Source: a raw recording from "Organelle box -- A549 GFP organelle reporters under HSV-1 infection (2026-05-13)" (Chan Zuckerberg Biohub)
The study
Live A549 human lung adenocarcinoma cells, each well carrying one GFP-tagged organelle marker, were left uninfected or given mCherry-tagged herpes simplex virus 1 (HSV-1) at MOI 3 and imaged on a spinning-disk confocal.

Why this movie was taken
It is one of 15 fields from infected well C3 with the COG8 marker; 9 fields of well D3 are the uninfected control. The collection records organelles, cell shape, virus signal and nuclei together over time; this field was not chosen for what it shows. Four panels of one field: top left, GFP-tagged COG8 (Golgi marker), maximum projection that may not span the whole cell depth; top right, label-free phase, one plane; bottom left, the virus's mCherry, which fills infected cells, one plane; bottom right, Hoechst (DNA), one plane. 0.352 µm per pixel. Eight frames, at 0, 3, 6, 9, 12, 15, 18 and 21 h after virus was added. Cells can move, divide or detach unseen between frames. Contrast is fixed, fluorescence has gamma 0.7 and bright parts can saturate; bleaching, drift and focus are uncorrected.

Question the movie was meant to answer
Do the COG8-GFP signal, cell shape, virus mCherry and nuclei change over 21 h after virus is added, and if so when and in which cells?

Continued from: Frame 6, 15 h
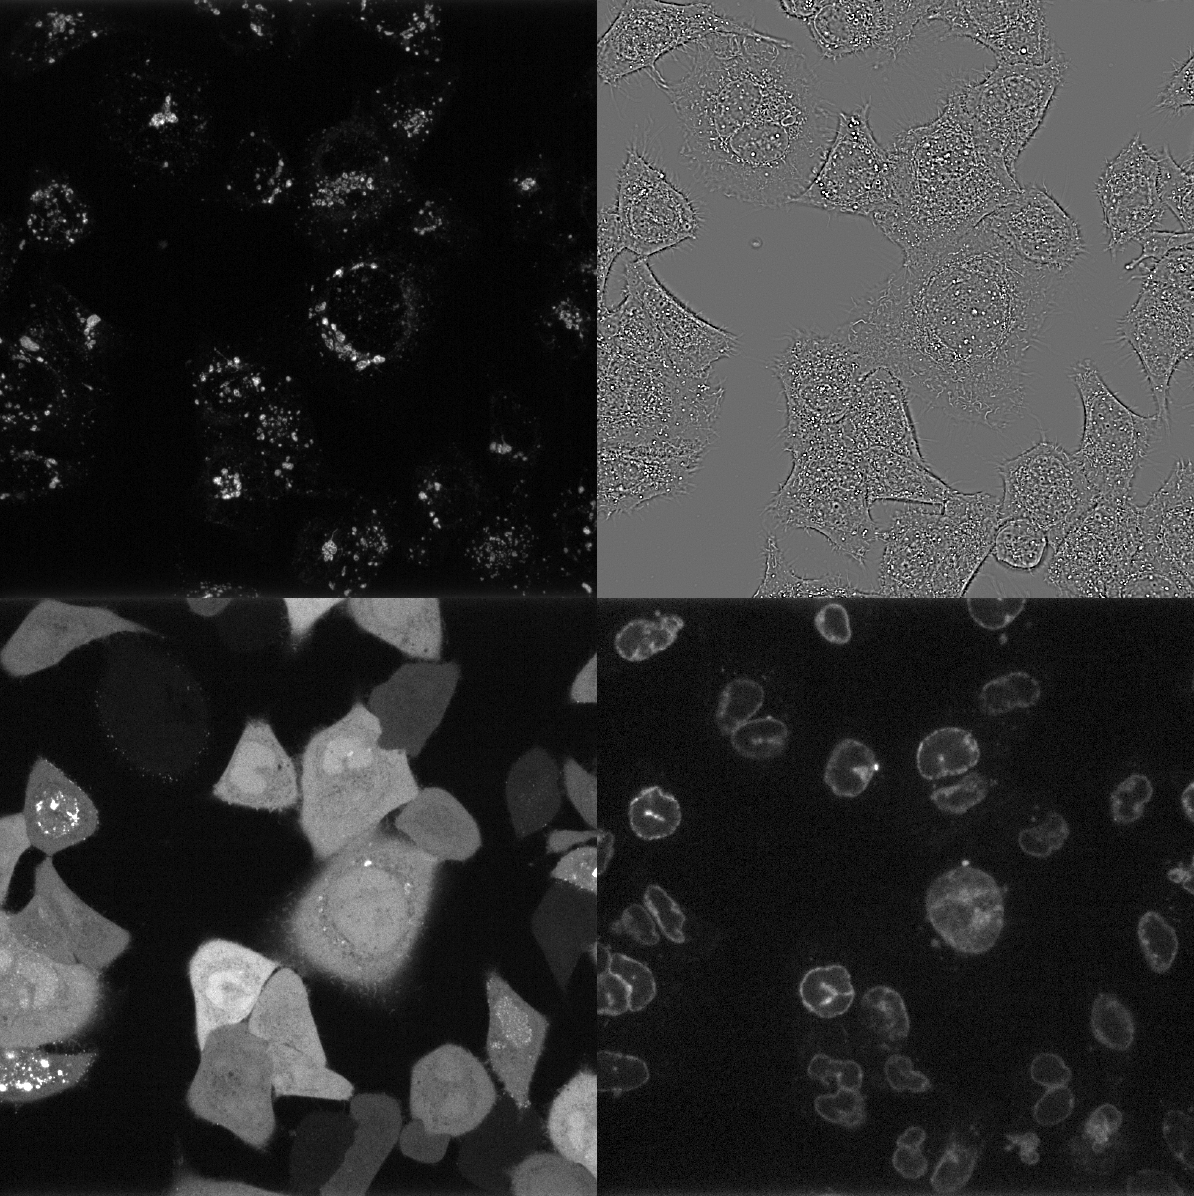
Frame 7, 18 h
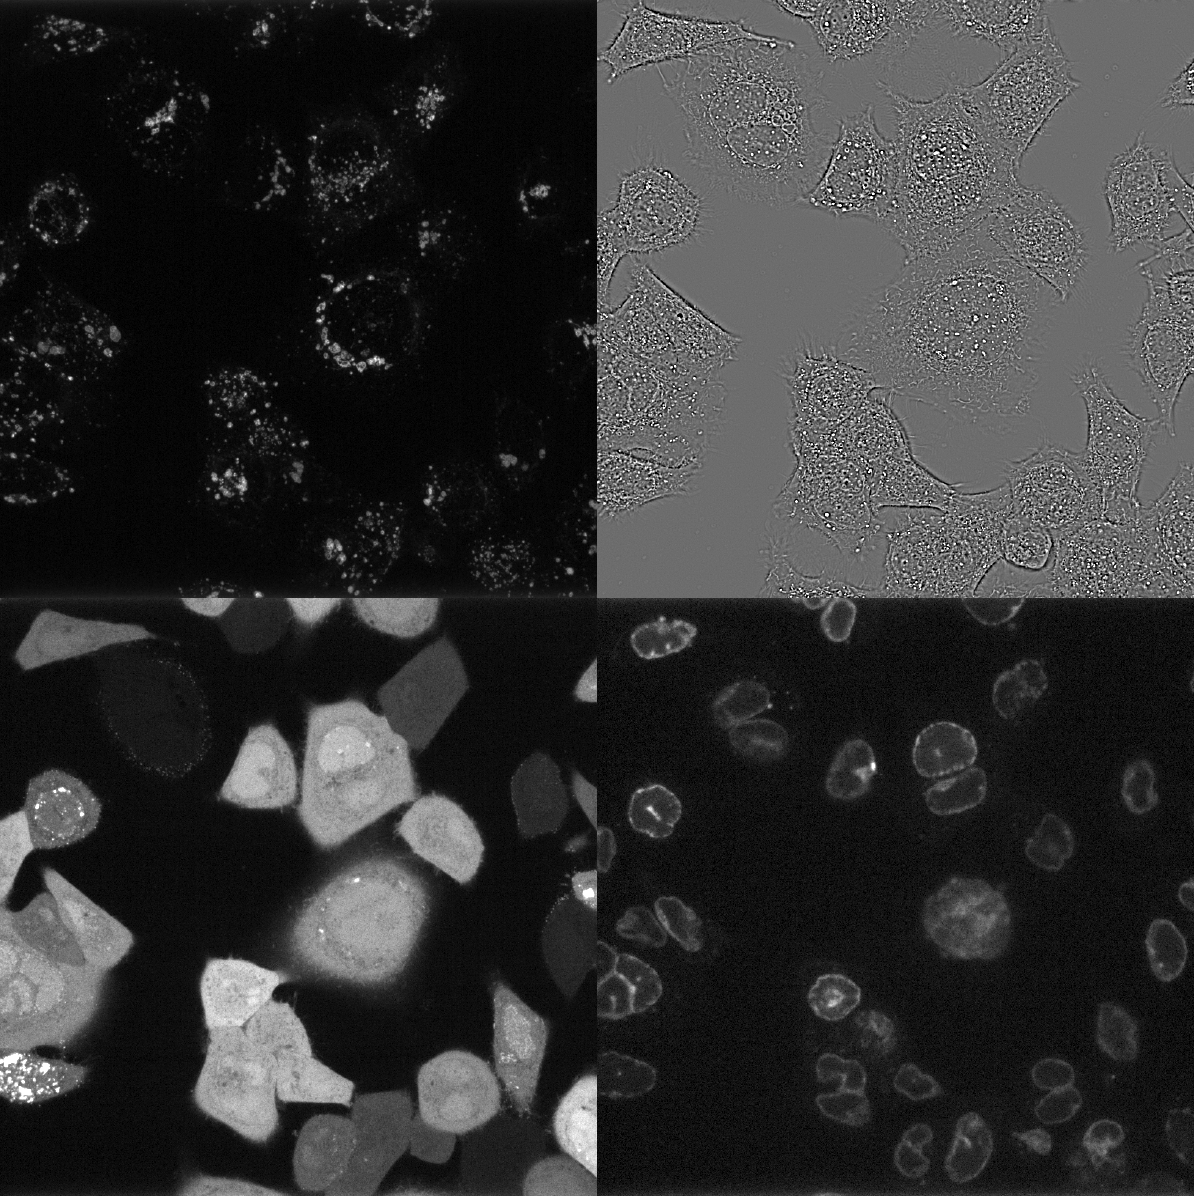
Lagging cells are now entering strong viral expression, while advanced ones continue to reorganise their nuclei. mCherry about doubles in the cell at the giant's upper side and rises almost as steeply in the lower central island, where neighbours had already filled.

In the two-nucleus cell above the giant, nuclear mCherry nearly fills the first nucleus apart from the remaining chromatin spur, and the lagging nucleus has widened by about a quarter, with its DNA mostly at the rim, so replication compartments are probably still expanding. Its COG8, in small pieces on one side at 15 h, has opened into fine puncta around the nucleus: dispersal came late here. The cell below the giant has drawn in, its nuclear cross-section has shrunk by about a fifth, and its nuclear mCherry lobes have evened out with the cytoplasm; leakage from the nucleus or a changed focal slice could each explain that. In the tapered left-edge cell, mCherry bodies have shifted from the nuclear interior to an arc near its edge, perhaps viral protein relocating, though one focal plane cannot exclude a changed slice.

The binucleate cell's COG8 core has loosened while its mCherry stays very faint; more mCherry specks along its margin might be attached virus. The giant keeps its swollen Golgi ring. Most cells remain spread, so widespread lysis has not begun.

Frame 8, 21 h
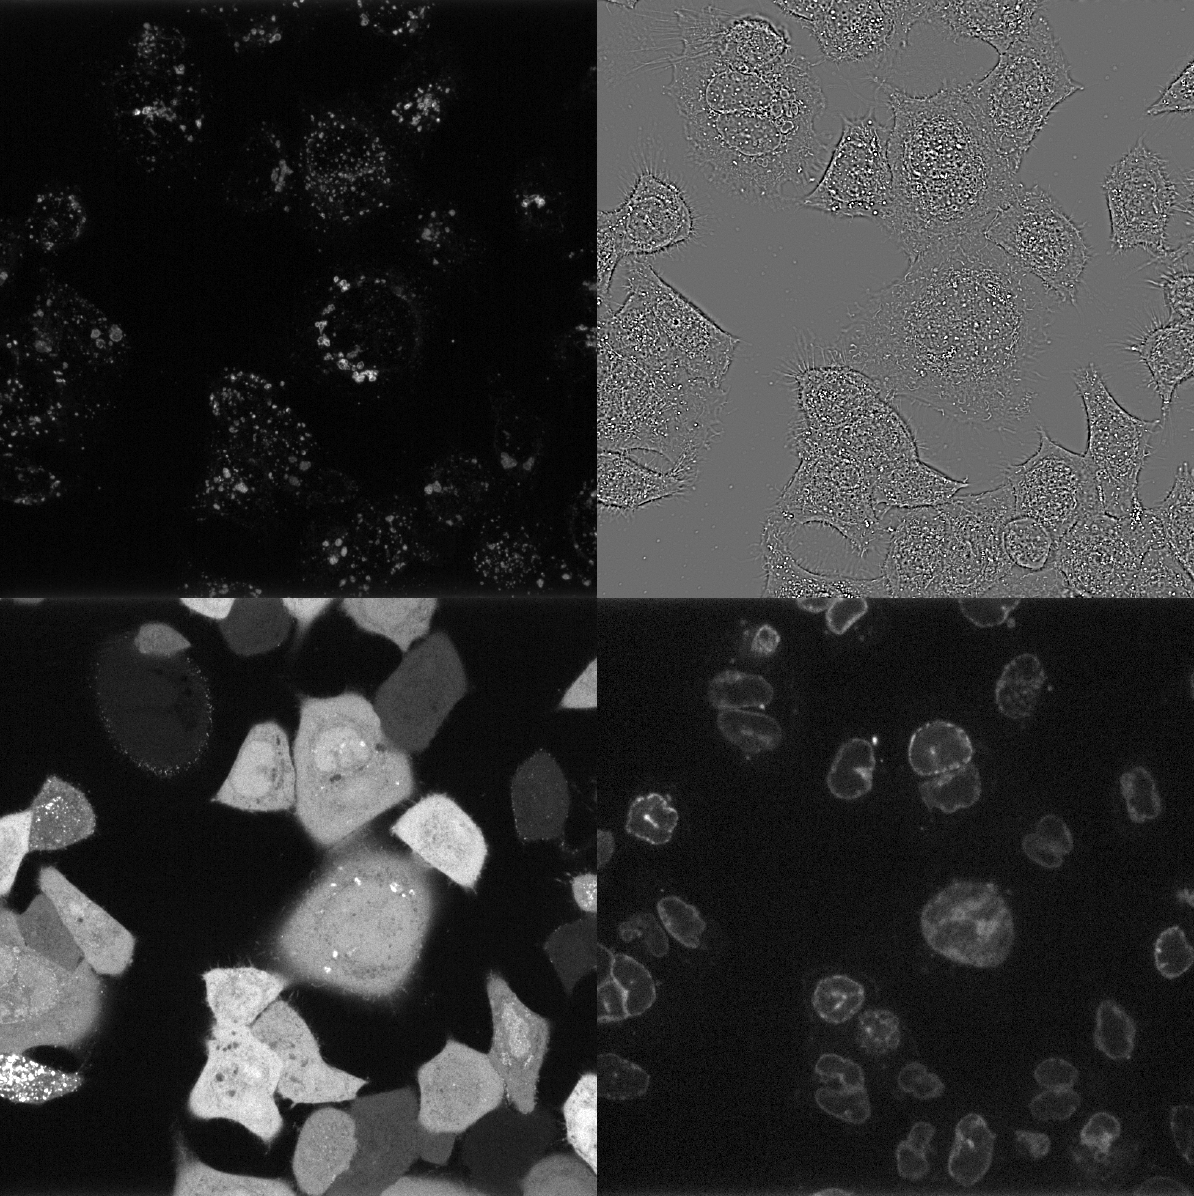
By 21 h infected cells are turning vacuolar and a few have shrunk, but the field has not lysed: cells still cover about 69% of it, as they have since 12 h. The elongated mCherry-positive cell above the binucleate cell has withdrawn into a small body against it, leaving retraction fibres; its small, compact nucleus suggests late cytopathic collapse or early death. The left-edge cell with nuclear mCherry bodies has also narrowed: its nucleus is crumpled and its mCherry arc has loosened into scattered spots.

In the lower central island, COG8 clusters have thinned into dispersed puncta, and mCherry-excluding holes have about doubled in number and grown, probably vacuoles from disturbed endosomal traffic. The giant cell's perinuclear mCherry spots enlarge and multiply beside its thinning Golgi ring, fitting viral protein building up at membranes or lysosomes, and its nucleus widens again.

The binucleate cell's COG8 breaks up further as its mCherry rises by about three-quarters, its steepest gain since 12 h, though it remains far dimmer than its bright neighbours. So a lagging cell is still advancing. In the two-nucleus cell above the giant, the dark notch in nuclear mCherry is wider, but the matching chromatin spur was there at 18 h, so this may be a focal-slice effect rather than renewed division of the compartment.

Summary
HSV-1 turns the nucleus into a genome factory, then uses the secretory pathway for envelopment; COG8 reports the Golgi in that pathway. At 0–3 h most cells kept compact Golgi, and some showed probable recent division. By 6 h a subset filled faintly with mCherry, and several nuclei had chromatin pushed to the rim and septa around Hoechst-poor areas, probably replication compartments. The giant cell's COG8 ribbon had already broken into swollen pieces. Expression was nearly field-wide by 12 h but staggered: some cells rose steeply only at 15–21 h. Golgi breakdown was staggered too, and not in step with reporter level: one cell lost its compact Golgi by 9 h while barely positive, whereas the bright two-nucleus cell above the giant had nuclear gaps at 6 h yet kept its pieces clustered through 15 h. Cells narrowed by 6 h; some re-spread, but total cover stayed near 66–70%. By 21 h a few had shrunk and several were vacuolar, but most still adhered. In fibroblasts, HSV-1 fragments the Golgi late, along with loss of the microtubule organising centre (PMC7948757); that probably contributes here, but this movie does not test it.

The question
Yes, all four change. mCherry appears between 3 and 6 h in a subset and spreads to most cells by 12 h. Chromatin margination is clear from 6 h, and nuclear mCherry lobes from 9 h. COG8 breaks up from 6 h in early cells and by 15–21 h in most others. Narrowing is clear by 6 h, with collapse of one cell at 21 h. The 6, 9, 15 and 21 h frames show this best. Uninfected fields of well D3 support a link to infection: they fill with cells by about 15 h, keep dividing, and keep compact Golgi. Separate COG8 pieces rise from about 220 to 520 here, while changing little there. Total COG8 signal falls nearly 60% in this field and two others of the same well, against a change between a 24% fall and an 18% rise in three control fields, so bleaching is not the main cause of that loss. Hoechst dims in both wells, so its loss is less telling. These are fields from one infected and one control well; one cell had scattered COG8 at 0 h, and 3 h gaps hide the order of events in many cells.

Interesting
First, cells may fuse early. The two nuclei of the bright cell above the giant lay in separately outlined cells, each with its own Golgi, at 3 h; at 6 h they share one outline and an even mCherry fill, and stay that way. Only one had clear chromatin gaps at 6 h, the other by 9 h, so viral replication may start independently in each nucleus. Confidence is moderate, since binucleate cells also arise otherwise, as in the cell whose division failed near the lower right. A membrane marker, faster sampling and ICP8 staining would test it.

Second, the giant cell's nuclear cross-section about doubles between 6 and 21 h, while its Hoechst becomes diffuse instead of rim-bound. Nuclear volume is known to rise as replication compartments form (PMC7948757); viral DNA taking up Hoechst could add to the diffuse signal. The enlargement is fairly sure, its cause is not; z-stacks, viral-DNA FISH and a polymerase inhibitor would help.

Third, the broad binucleate cell, itself apparently two cells at 3 h, stays very dim, yet gains mCherry specks along its margin by 15 h, loses Golgi compactness and brightens by about three-quarters at 21 h. It may be carrying neighbour-derived virus while its own expression is delayed. Confidence is low; capsid and surface-glycoprotein staining, plus neutralising antibody added after entry, would distinguish late spread from slow primary infection.

